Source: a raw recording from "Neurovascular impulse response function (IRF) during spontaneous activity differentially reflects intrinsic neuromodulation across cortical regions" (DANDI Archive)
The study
The authors image the dorsal cortex of awake, head-fixed mice during spontaneous activity and ask whether the coupling between neuronal activity and blood signals depends on neuromodulators such as norepinephrine. Some mice were recorded before and after noradrenergic receptor blockade.

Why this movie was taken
It is one of a series from one female Thy1-jRGECO1a mouse (Thy1_302, implanted cannula), here 40 to 50 min after injection of the blockers; a baseline recording exists. No stimulus is given. Left: jRGECO1a, population neuronal calcium (brighter is more). Right: total haemoglobin, i.e. blood volume, from reflectance (dilating vessels brighten). Both show the same one-hemisphere window, anterior up, possibly rotated or mirrored; single cells are not resolved. Values are changes from each pixel's clip median, so resting levels are not visible. The clip is 54 s (0.3 s per frame) of a 10 min recording; every second haemoglobin frame is interpolated. Smoothed; fluorescence corrected for haemoglobin absorption, but vessel artefacts can remain; motion and bleaching uncorrected. Scale not recorded. Pupil was about 27-32% of eye diameter until 16 s, peaked at 50% at 22-24 s and was 32% at the end; whisking was highest at 16-22 s, body movement at 20-22 s.

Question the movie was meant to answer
Under noradrenergic blockade, how do spontaneous calcium and blood volume vary over space and time, and how do they relate to each other and to arousal?

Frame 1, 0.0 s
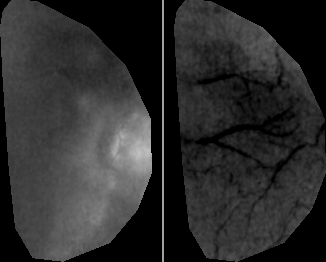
The system is one hemisphere of awake mouse cortex, where excitatory pyramidal neurons share tissue with pial arteries, penetrating arterioles, capillaries and veins. In Thy1 lines jRGECO1a is mainly in layer 2/3 and 5 pyramidal cells, usually more strongly in layer 5 (PMC6181368), so its signal reports pooled spiking and synaptic calcium entry, including in neuropil. Normally, active neurons, interneurons and astrocytes relax arteriolar smooth muscle, and blood volume rises about a second or more later. Locus coeruleus norepinephrine, released with arousal, excites cortex through its receptors and can constrict arterioles. With those receptors blocked, the recording asks how calcium, blood volume and arousal still relate.

The mouse is now in a low-arousal state, with a small pupil. Neurons in a lateral patch, probably lateral sensory cortex, are well above their clip median, with a weaker band extending posteriorly, while medial and anterior populations are lower; the thin streak inside the patch may be residual vessel artefact. The lateral arterial trunk holds less blood than its own median, which suggests it is relatively constricted, and so does a forked vessel that converges on the midline, probably a vein. The parenchyma is below its median almost everywhere, slightly fuller anterolaterally. The active patch has no matching blood increase yet: the response may lag, or a wider vascular state may dominate. One frame cannot separate these.

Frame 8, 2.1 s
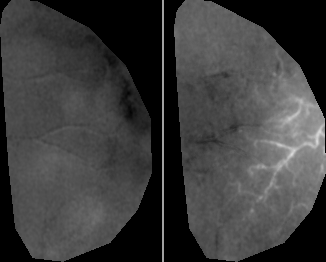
Lateral arteries are now dilating after repeated bursts of neuronal activity, so neurovascular coupling still works here with noradrenergic receptors blocked. The first calcium patch collapsed within 0.3 s. Activity then appeared along the anterolateral margin at 0.6 s, in lateral cortex by 0.9-1.2 s and most strongly at the lateral edge at 1.5 s, before falling back by 2.1 s, with that margin now below its median. Such brief, shifting patches suggest local networks alternating between active and quiet states, as in drowsy cortex; the pupil stays small.

Blood volume changes more slowly: lateral tissue and fine branches fill from about 1.2 s, and the larger trunk follows by 1.8-2.1 s. This order could reflect dilation conducted upstream through endothelium, although the trunk also started lower. The delay favours the lagged response raised earlier, probably summed over several bursts. Parenchyma also fills more widely, while the forked vein and nearby medial vessels remain below median, so a broader vascular change may contribute.

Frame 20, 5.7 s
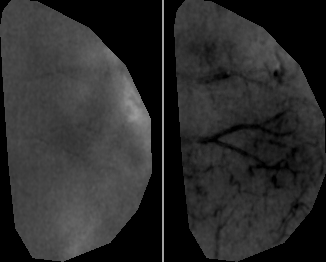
Lateral arteries complete their dilation and then lose the added blood, while neurons below have already begun firing again. The arterial tree fills farthest posteriorly and medially at 2.7-3.3 s, over a second after the 1.5 s burst, then empties by about 5.1 s. Calcium is low anterolaterally at 2.1-2.7 s, and blood volume there starts falling first, by 3.3 s, which fits a local, delayed response. Fading dilator signals and returning smooth-muscle tone probably drive the emptying, though slow vasomotion could contribute; effective blockade would make noradrenergic constriction an unlikely cause.

At 4.2-4.5 s a strong lateral burst coincides with falling blood volume, then activity shifts anterolaterally by 5.1 s and back to the lateral margin by 5.7 s. Anterolateral tissue is now slightly fuller, perhaps the start of the next response.

The forked vessel is deepest below median at 5.7 s, with the arteries also low. Its convergence on the midline, where large pial veins drain toward the sagittal sinus (PMC11931294), supports calling it a vein. Its level swings within half a second, at 4.2-5.4 s for example, so small tissue shifts make its timing unreliable.

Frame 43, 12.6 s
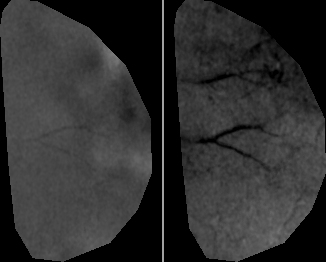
Blood volume is now following the neurons region by region, with a delay, while the pupil stays small, so these cycles need no pupil-visible arousal, though some body movement occurs at 6-8 s. Anterolateral arteries dilate at 6.0-6.9 s, about a second after activity at the lateral margin, confirming the response I suspected was starting. The lateral edge fires at 6.3-6.6 s, then central and posterior cortex at 6.9 s; lateral arteries brighten by 8.1 s, then the posterior arterial tree at 9.0 s, when neurons there are already quiet.

Anterolateral populations fire hardest at 8.1-9.0 s, fall sharply, and are deeply suppressed at 11.4 s, probably a shared silent phase of low-arousal cortex. Blood volume there rises only modestly at 10.2 s, so gain is not fixed: recently dilated arteries may have less reserve, or a brief peak was missed. By 12.6 s the same tissue has emptied, consistent with lost neuronal drive, while posterior tissue stays fuller. The forked vessel stays below median until 8.7 s as neighbouring arteries fill, supporting its identity as a vein; its paired edges at 9.0 s suggest movement.

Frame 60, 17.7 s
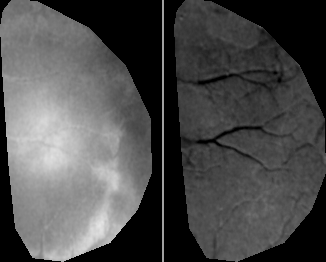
The cortex now switches from shifting local bursts to widespread activation as the mouse starts whisking and moving. Until 16.5 s the old pattern holds: the lateral margin fires strongly at 14.4 s, anterolateral populations fall silent at 15.0 s, lateral cortex fires at 15.3 s and the whole anterolateral margin at 16.2-16.5 s. A posterolateral arc joins at 16.5 s and dominates by 16.8 s; activity dips, then by 17.4-17.7 s calcium is high across most of the hemisphere, peaking in that arc and a medial patch, possibly posterior parietal or trunk somatosensory cortex; the lateral margin stays relatively low. Acetylcholine, thalamic drive and sensory feedback could recruit these neurons without noradrenergic receptors, if the block is effective.

Blood volume has not followed yet. Tissue fills to about median by 13.8-14.4 s, then lateral arteries lose blood until 16.2-16.8 s despite the 14.4 and 15.3 s bursts, while small anterolateral vessels brighten, so coupling is patchy. Blood stays steady, about 1 µM below median, during the calcium jump, so a haemoglobin-correction error is unlikely to cause it. The forked vessel's flip between 15.9 and 17.7 s may include movement, so its blood changes are less certain here.

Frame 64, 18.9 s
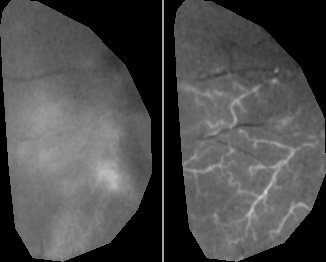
Arteries across most of the hemisphere now dilate almost together, answering the widespread activation that began with whisking, while much of that neuronal activity is already ending. Calcium stays high medially and in the posterolateral arc until 18.3 s, then falls stepwise, to about half its medial peak by 18.9 s. Arteries in the lateral, posterior, central and medial territories begin filling between 18.0 and 18.6 s, over a second after the arc became active, and are fuller still at 18.9 s. This near-synchrony contrasts with the earlier region-by-region responses; shared neuronal drive probably causes it, perhaps aided by cholinergic dilation. It also precedes the pupil's peak, so strong dilation survives the block, if effective.

Anterior tissue fills little. One lateral patch, possibly whisker cortex receiving whisking feedback, stays active beneath filling arteries, so haemoglobin absorption alone is unlikely to explain the wider calcium fall. The forked vessel is still deeply low at 18.0 s and gains much less than the arteries by 18.9 s, again fitting a vein; its bright lines in the calcium signal are probably vessel artefact.

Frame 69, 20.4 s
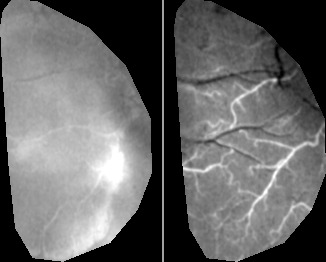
A second, stronger activation now sweeps through the neurons as body movement begins, while arteries are still dilating after the first. Calcium sinks broadly at 19.2 s, including in the possible whisker patch, returns medially by 19.5 s, then rises across the hemisphere from 19.8 s. By 20.4 s that lateral patch is intense and the posterolateral arc active, probably because movement and whisker feedback add to ascending drive. The anterolateral margin lags behind.

Arteries fill substantially until 19.8 s, then more slowly to 20.4 s, so this blood volume mostly answers the 17-18 s activation; a response to the new burst should come about a second later.

The forked vessel and others anteriorly darken sharply from about 19.5 s while tissue around them fills, again vein-like. Other awake mice show an early blood-volume fall in large draining veins when locomotion starts, before cortical filling (PMC11931294). Raised intracranial pressure or dilating arteries may squeeze them, though movement could contribute. Vessel-shaped calcium lines are probably correction residue; the broad lateral patch exceeds them.

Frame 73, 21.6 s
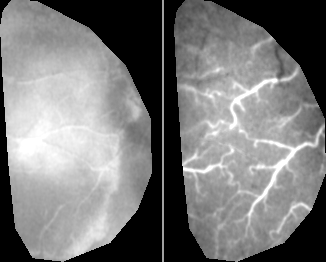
Cortical neurons reach their strongest activation yet during body movement, and the arteries begin a second filling about a second after this wave started. The possible whisker patch falls at 20.7 s, then at 21.0 s fires intensely and extends anteromedially within a hemisphere-wide calcium rise. It weakens by 21.6 s while the medial patch strengthens, perhaps because body or hindlimb feedback, or parietal processing, is recruited as whisker input drops. Most of the anterolateral margin stays relatively low, so the drive is not uniform.

Arterial trunks fill faster again from about 20.4-21.0 s, and by 21.6 s anterior branches and parenchyma are fuller too. This is the delayed response I expected, stacked on the first, so the arteries still had dilatory reserve.

The forked vein recovers above its median by 21.0-21.6 s while the arteries are fullest, so dilating arteries alone are unlikely to have squeezed it. Faster inflow refilling the veins, or easing intracranial pressure, fits better, though movement may contribute.

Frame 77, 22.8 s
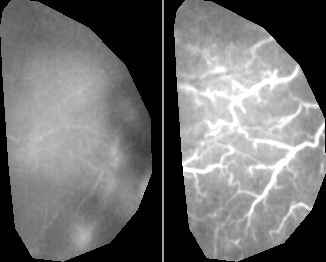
Cortical neurons fire one more intense burst as body movement ends, then begin to quieten while arteries keep filling. By 21.9 s calcium spans medial and central cortex and the possible whisker patch, continuing the medial rise seen at 21.6 s. By 22.2 s the focus has moved anteriorly, perhaps into limb or motor cortex, while the anterolateral margin stays relatively low; the brightest activity exceeds the displayed range, so its true peak is higher. Calcium across the hemisphere drops by about a third by 22.5 s and by half at 22.8 s, probably as movement feedback and ascending drive fall, leaving a small posterior focus. The pupil is near its peak, so pupil size outlasts this activation.

Arteries widen their signal and parenchyma fills almost everywhere, including anteriorly, by 22.5-22.8 s. This fits the delayed response to the 21.0 s wave; the latest burst should prolong it. Blood rises too smoothly to explain the sudden calcium drop at 22.5 s. Thin veins dip at 22.2 s, then recover as inflow probably reaches them, though movement may contribute.

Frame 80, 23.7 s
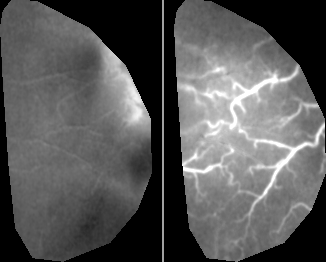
The cortex is leaving its movement-related state: most pyramidal populations keep quietening, while the anterolateral margin, relatively quiet during movement, now fires strongly. The posterior focus is gone by 23.1 s and the possible whisker patch fades by 23.4 s. Activity appears at the anterior end of the margin at 23.1 s, extends posteriorly along it by 23.4 s and is strongest at 23.7 s, beside suppressed lateral and anterior tissue. This resembles the earlier local bursts, probably as movement-related drive wanes, though unmeasured orofacial activity could contribute. The pupil is still near its peak, so pupil size alone does not predict this pattern.

Arteries stay well filled, but blood volume has passed its peak. Parenchyma and finer branches lose blood from about 23.4 s, most clearly anteriorly and posteriorly, while central tissue stays fuller. I expected the 21.9-22.2 s burst to prolong filling; it has not done so broadly, perhaps because dilation was near its ceiling. Blood has not yet risen at the newly active margin, consistent with the usual lag.

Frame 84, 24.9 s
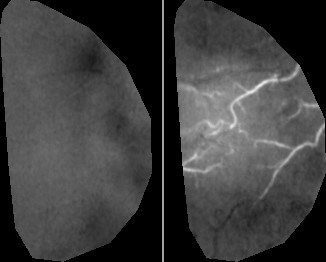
The activation at the lateral margin proves to be a travelling wave, and the arteries are now shedding the blood gained during movement. From 23.7 s the active neurons shift from the anterolateral margin posteriorly along the lateral edge, weakening by 24.6 s and silent by 24.9 s, with depressed patches in their wake. Horizontal connections probably recruit neighbouring populations in turn, each then entering a quiet phase, although sequential orofacial input could mimic this.

Fine arterial branches fade first, posteriorly and anteriorly, while trunks dim but remain filled. Posterior and anterior parenchyma drops below median by 24.6-24.9 s, whereas medial and central tissue stays fuller. All these territories have lost about 3 µM of haemoglobin since 22.8 s, so medial and central tissue stays fuller mainly because it filled more, which fits the prominent 21.9-22.2 s burst there rather than a slower emptying. Returning smooth-muscle tone after lost drive is the likely cause of the fall. The lateral margin still shows no clear blood rise over a second after its activation began, so that response is weak, late, or masked by the general emptying.

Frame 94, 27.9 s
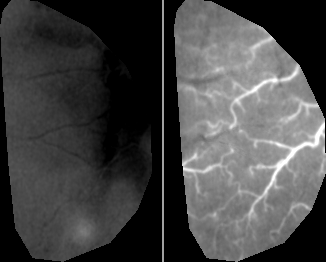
Local burst dynamics resume, although the pupil is still wide, and grow into two broad activations that end in deep lateral silence. The anterolateral margin and a lateral patch fire briefly at 25.2 s, then the margin falls deeply silent at 26.1 s. Neurons in a posterolateral focus begin firing at 25.8 s and strengthen by 26.4 s. At 26.7 s the lateral edge fires intensely and activity spreads across lateral and central cortex; it partly fades at 27.0 s, and a second activation covers about half the hemisphere, mainly anteriorly and laterally, at 27.3 s. By 27.9 s anterolateral populations are far below median, probably a shared silent phase like that at 11.4 s, leaving a small posterior focus active. The deepest silence falls below the displayed range, which sharpens its straight border.

Arteries keep emptying until 25.8 s, then broadly refill from 26.4 s, before either broad activation. Those cannot have started the filling; the 25.2 s margin burst, a late response to the earlier lateral wave, or slow vasomotion might. By 27.9 s posterior branches are full too, probably now aided by the 26.7 s burst. The veins recover last, fitting downstream refilling.

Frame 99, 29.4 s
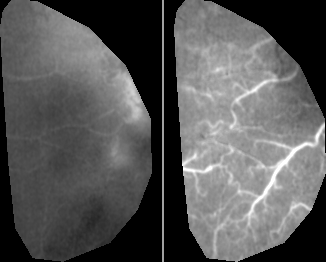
Blood volume across most of the hemisphere now peaks, about 1.5 s after the 26.7-27.3 s activations, while anterolateral neurons alternate between deep silence and renewed firing. A burst beside the silent zone at 28.2 s weakens by 28.5 s; silence deepens again by 28.8 s, then the anterior margin fires intensely at 29.1 s. By 29.4 s activity has moved posteriorly along the lateral edge, with a separate lateral patch active, repeating the route of the 23.1-24.6 s wave. Local recurrent excitation and rebound from a shared silent phase could explain this. The silent border softens and shifts between frames, so it is not a fixed artefact, although its deepest part falls below the displayed range.

The main lateral, medial and posterior arteries are fullest at 28.2-28.8 s, nearly as full as during movement. Anterolateral branches and parenchyma already empty from about 28.8 s, roughly a second after their neurons fell silent, fitting lost neuronal drive, so blood control remains regional. The new wave is too recent to have refilled the margin. The forked vein and its anterior neighbour recover and now exceed their medians, supporting delayed downstream filling.

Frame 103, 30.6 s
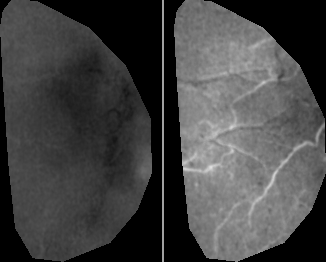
Anterolateral neurons keep cycling between bursts and silence every one to two seconds, while the arteries return toward resting tone across most of the hemisphere. The wave at the margin moves posteriorly along the lateral edge and weakens by 30.0 s. Neurons then reignite along the whole anterolateral margin at 30.3 s, and by 30.6 s a broad lateral and anterior territory is deeply silent, with only a small posterior part of the edge still active. Recurrent excitation followed by a shared silent phase, as in slow-wave-like cortex, would explain this even with the pupil still wide, though rhythmic orofacial input could too.

Arteries and fine branches dim from 29.7 s, posteriorly as well as laterally, probably because the drive from the 26.7-27.3 s activations has ended. Anterolateral tissue, by contrast, stops emptying at 30.0 s and regains a little blood by 30.6 s, about 1.5 s after firing resumed at 29.1 s. This small rise against the general emptying fits a weak delayed response to the margin burst.

The forked vein now shows paired bright and dark edges, suggesting tissue shift, so I should not count its latest brightening as downstream filling.

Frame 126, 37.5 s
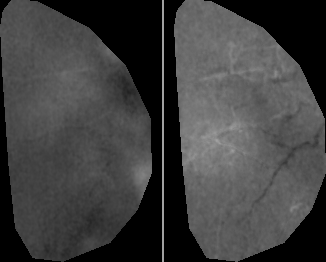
Anterolateral cortex keeps alternating between silence and firing, and its blood volume now follows both, about one to two seconds late. Central, medial and posterior neurons fire at 31.8 s while the anterolateral margin is silent. A posterolateral focus persists at 33.0 s, the lateral margin flashes at 33.3 s, and the whole margin fires intensely at 33.9-34.5 s. Blood there is deeply low at 34.2 s, probably reflecting the preceding silence, then recovers by 35.1 s and exceeds median by 36.3 s, when neurons are silent again. This filling is clearer than after the margin bursts at 29-30 s, perhaps because the arterioles had more dilatory reserve. Neurons along the margin fire strongly once more at 36.6 s. Vessel-like mottling means residual artefact may deepen the silence at 36.3 s.

Medial and central tissue fills by 33.0 s, fitting the 31.8 s activation. The lateral artery and its branches empty most by 36.3 s, after neurons around them quieten at 34.2 s, then partly recover by 37.5 s as a focus reappears at the lateral edge. The forked vein brightens at 32.4 s, just after the lateral trunk empties, consistent with delayed drainage, though movement may contribute.

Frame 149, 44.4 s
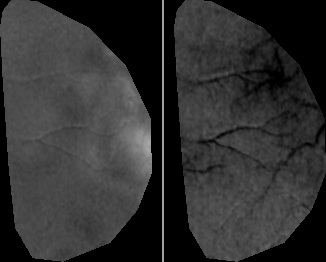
Blood now drains from the whole hemisphere, to its lowest of this interval at 44.4 s, although anterolateral and lateral neurons keep cycling. A small posterolateral focus, near the possible whisker patch, fires very intensely at 38.4 s beside deep anterolateral silence, then fades as the lateral margin fires at 38.7-39.0 s. Blood over that focus does not rise in the next two seconds, so even a strong brief burst can go unanswered. Activity concentrates anterolaterally by 39.9 s beside deep lateral silence. By 42.0 s the anterolateral margin is itself silent while a posterior focus fires; vessel-like mottling again suggests artefact deepens this. Activity returns at the lateral margin by 43.2 s.

Anterolateral vessels are low at 39.9 s, partly refill by 42.0 s, then empty by 44.4 s below any earlier level there, fitting delayed responses to the burst and the silence. Medial vessels and parenchyma also empty, so a wider fall is superimposed. Most neurons there are near median, so returning arterial tone, slow vasomotion or a systemic change is likelier than local silence alone. If the block holds, noradrenergic constriction is not needed.

The forked vein falls with the arteries, and its paired edges at 43.2 s indicate tissue shift, so its timing is uncertain.

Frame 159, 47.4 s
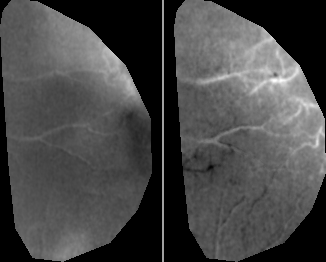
Anterolateral and lateral arteries now refill strongly from the low at 44.4 s, answering a rapid series of bursts in the neurons beneath, the later ones around a body movement at 46-48 s. Lateral-edge firing shifts to a small anterolateral focus by 45.0 s and recruits most of the lateral margin by 45.3 s. It is strong laterally at 45.9 s, then at 46.2 s the whole anterior and anterolateral cortex fires in the largest burst of this series, so activity here spreads anteriorly, opposite to the earlier waves. Blood volume begins rising anterolaterally by 45.6-45.9 s and is high by 47.4 s, so the bursts probably sum, acting on arterioles with ample dilatory reserve. Posteromedial vessels and posterior branches stay low, so dilation follows local drive rather than a systemic rebound.

Anterolateral neurons fall deeply silent at 46.8 s while a posterior focus fires, then reactivate by 47.1-47.4 s as the lateral edge goes quiet. Vessel-shaped residue may exaggerate both swings, but blood rises steadily throughout, so absorption alone cannot explain the reversal.

The forked vein fills almost alongside these arteries, not clearly last. Rapid drainage or the tissue shift suggested by its paired edges could contribute, but its identity is less certain.

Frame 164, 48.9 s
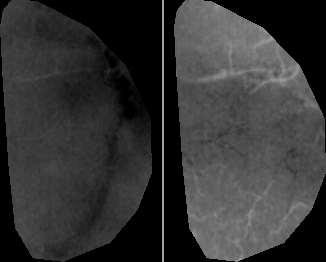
Pyramidal populations fall from scattered firing into a hemisphere-wide quiet phase, while arteries still answer the activity that came before. At 47.7 s the anterolateral margin, a medial patch and the posterior focus are active together. The margin collapses by 48.0 s, the posterior focus fades, and the medial patch is nearly gone by 48.6 s. Silence deepens along the lateral margin and then the posterolateral arc, the band that led activation during whisking, so this arc may be a functional unit that switches up or down together. A shared loss of recurrent excitation is probable; the mottled margin remains partly artefact.

Posterior arteries, still low at 47.4 s, fill past their median by 48.0-48.3 s and are fullest by 48.6 s, one to two seconds after the posterior focus fired. Lateral branches empty roughly a second after the lateral edge went quiet, while anterolateral arteries dim but stay full. Blood volume thus still maps recent local activity, and the new silence should lower it next.

The forked vessel drops below median as posterior arteries fill, again vein-like, although lateral arteries empty with it. Its line in the calcium signal fades in parallel, supporting correction residue.

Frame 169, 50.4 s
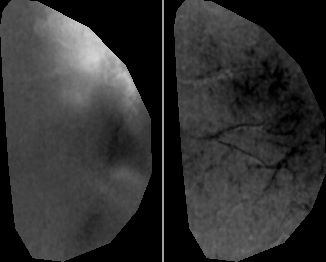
The silence predicted to lower blood volume now does so, and anterolateral neurons reignite just as their vessels empty. The lateral edge fires at 49.5 s as activity starts at the anterior margin. By 49.8 s anterior cortex, the lateral edge and a posterolateral patch are active, but the edge falls quiet by 50.1 s while the margin intensifies. By 50.4 s firing spreads into central-anterior cortex beside a silent lateral zone, probably rebound and local recruitment after the shared quiet phase.

Anterolateral arteries dim from 49.2 s and their territory is deeply blood-poor by 50.4 s, about 1-2 s after its neurons fell silent, fitting lost dilator drive. Posterior arteries fade too, so the fall follows the widespread quiet phase. Low haemoglobin could brighten residual fluorescence, but the lateral zone is equally blood-poor and dark, so absorption alone cannot explain the burst.

The forked vessel empties with the arteries rather than after them, so its timing no longer supports a vein; its midline convergence still does.

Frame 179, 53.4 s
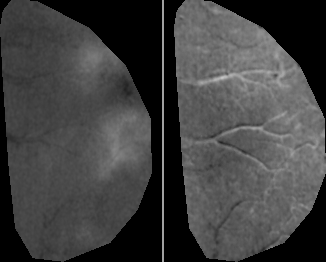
The anterolateral burst at 50.4 s is answered by arterial dilation that starts there and spreads posteromedially, while the rest of the hemisphere first drops to its lowest blood volume of the clip, at 51.6 s. By 51.0 s the anterolateral neurons are quiet and the lateral edge fires intensely, completing a posterior shift along the edge; a posterolateral focus follows at 51.3 s beside a silent margin. Anterolateral tissue starts filling by 51.3 s and is clearly fuller by 51.9 s, about 1-1.5 s after its burst, whereas medial and posterior arteries are deeply empty, probably still reflecting the earlier quiet phase. Lateral and posterior tissue fills by 52.5-52.8 s, and medial tissue regains its median by 53.4 s.

Medial neurons showed only a small patch at 51.0 s, so conducted dilation, slow vasomotion or recovery from the deep trough may extend the filling beyond local drive. Lateral and anterior populations fire again by 53.4 s, too late to explain it. With the pupil small again, this large cycle needs no pupil-visible arousal and, if the block holds, no noradrenergic signalling, although a body movement preceded it.

The forked vessel is still empty at 52.8 s as lateral arteries fill, again vein-like; its paired edges at 53.4 s indicate movement, making its brightening unreliable.

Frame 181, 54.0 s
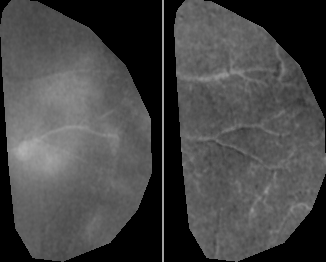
Neuronal activity now shifts from lateral to medial cortex, and the clip ends before any blood response to it can develop. The lateral and anterolateral patches fade by 53.7 s while a medial patch starts firing. By 54.0 s that patch is intense, and calcium has risen across central and medial cortex. It lies near the medial patch recruited during movement. The pupil is small, so marked pupil dilation is not required, but whisking rose in the last two seconds, so behaviour may contribute. Long-range cortical connections or shared thalamic drive probably recruit it.

Medial tissue had already recovered to its median before these neurons fired, so this burst cannot have caused that recovery; conducted dilation, vasomotion or returning tone remain possible. Parenchyma now loses blood broadly while fine posterior branches stay full, so the refill was brief; movement may contribute. The focal patch has no matching blood pattern, but the fork-shaped calcium line is vessel artefact.

Overall, blood volume often follows local activity by one to two seconds despite the blockade, but with variable gain and slower, wider fluctuations superimposed. This clip alone cannot isolate the blockers' effect.

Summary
Pyramidal neurons in this awake hemisphere alternate between local bursts, wider activation and quiet phases. Arterioles probably relax in response, so blood volume follows, often 1-2 s later. Until about 16 s, with a small pupil, brief bursts in lateral and anterolateral cortex were followed by regional filling (lateral at 2.1 s, anterolateral at 6.9 s). Whisking and movement brought widespread calcium activation at 17-18 s, and arteries across most of the hemisphere dilated almost together from 18.0-18.6 s. Stronger activations during body movement (20.4-22.2 s) added further filling, which peaked near 22.8 s. Neurons then quietened within about 1.5 s, whereas arteries emptied over about 3 s.

Afterwards local bursts resumed while the pupil was still wide. Broad activations at 26.7 and 27.3 s were followed by a second blood-volume peak at 28.2-28.8 s. Anterolateral blood volume tracked firing and silence with a lag. Blood fell broadly to 44.4 s, refilled anterolaterally by 47.4 s around a body movement, fell to the clip's lowest level at 51.6 s after a shared quiet phase, and recovered by 53.4 s. At 54.0 s medial neurons fired as the clip ended.

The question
The movie answers this partly. Calcium changes quickly in shifting regional patches; blood volume is slower, follows the vascular tree, and usually lags by 1-2 s (6.9-9.0, 34.2-36.3, 45.0-47.4 s). Within each territory the two correlate best at a lag of about 1.5 s (median r about 0.5), but the arousal episode carries much of this; from 25 s on r is only about 0.25. Gain varies: an intense posterolateral burst at 38.4 s evoked no local filling, and some filling precedes broad firing (26.4 s). In the single clear arousal episode both signals rose across most of the hemisphere (17.7-22.8 s), before or near the pupil's peak; calcium had largely fallen by 24.9 s, while trunks stayed full and the pupil stayed wide until about 38 s. Large blood cycles at 44.4-53.4 s occurred with a small pupil, though body movement at 46-48 s accompanied the first. In a baseline clip from the same mouse the blood pattern resembled the calcium pattern best 0.6-1.2 s later, against about 1.2-1.8 s here and about 2.4 s at 80-90 min after injection. This would fit slower coupling under blockade, but it is one mouse in clips of different arousal, and block efficacy is unverified.

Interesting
1. Activity travelled posteriorly along the lateral edge at 23.1-24.6, 29.1-30.0 and 50.1-51.0 s, but anteriorly at 45.9-46.5 s. A preferred recurrent pathway or sequential orofacial input could explain the repeated route. The route is fairly certain, the cause is not. Test with phase mapping across the full recording, face video and local silencing.

2. Medial tissue recovered from its deepest trough at 51.6 s to its median by 53.4 s, before its neurons fired at 53.7-54.0 s. Dilation may be conducted along endothelium, or reflect vasomotion or returning resting tone. Confidence is low to moderate, because weak or unlabelled-cell activity could be missed. Test by measuring arteriolar diameters while disrupting endothelial conduction.

3. Margin bursts evoked little filling at 23.7 s, when arteries were already dilated, but clear filling after 34.2 s, when blood was low. Dilatory reserve may set gain, although the unanswered 38.4 s burst began near median blood volume. Confidence is low from few events. Test with identical optogenetic bursts at different baseline diameters, and compare with the pre-blockade recording.

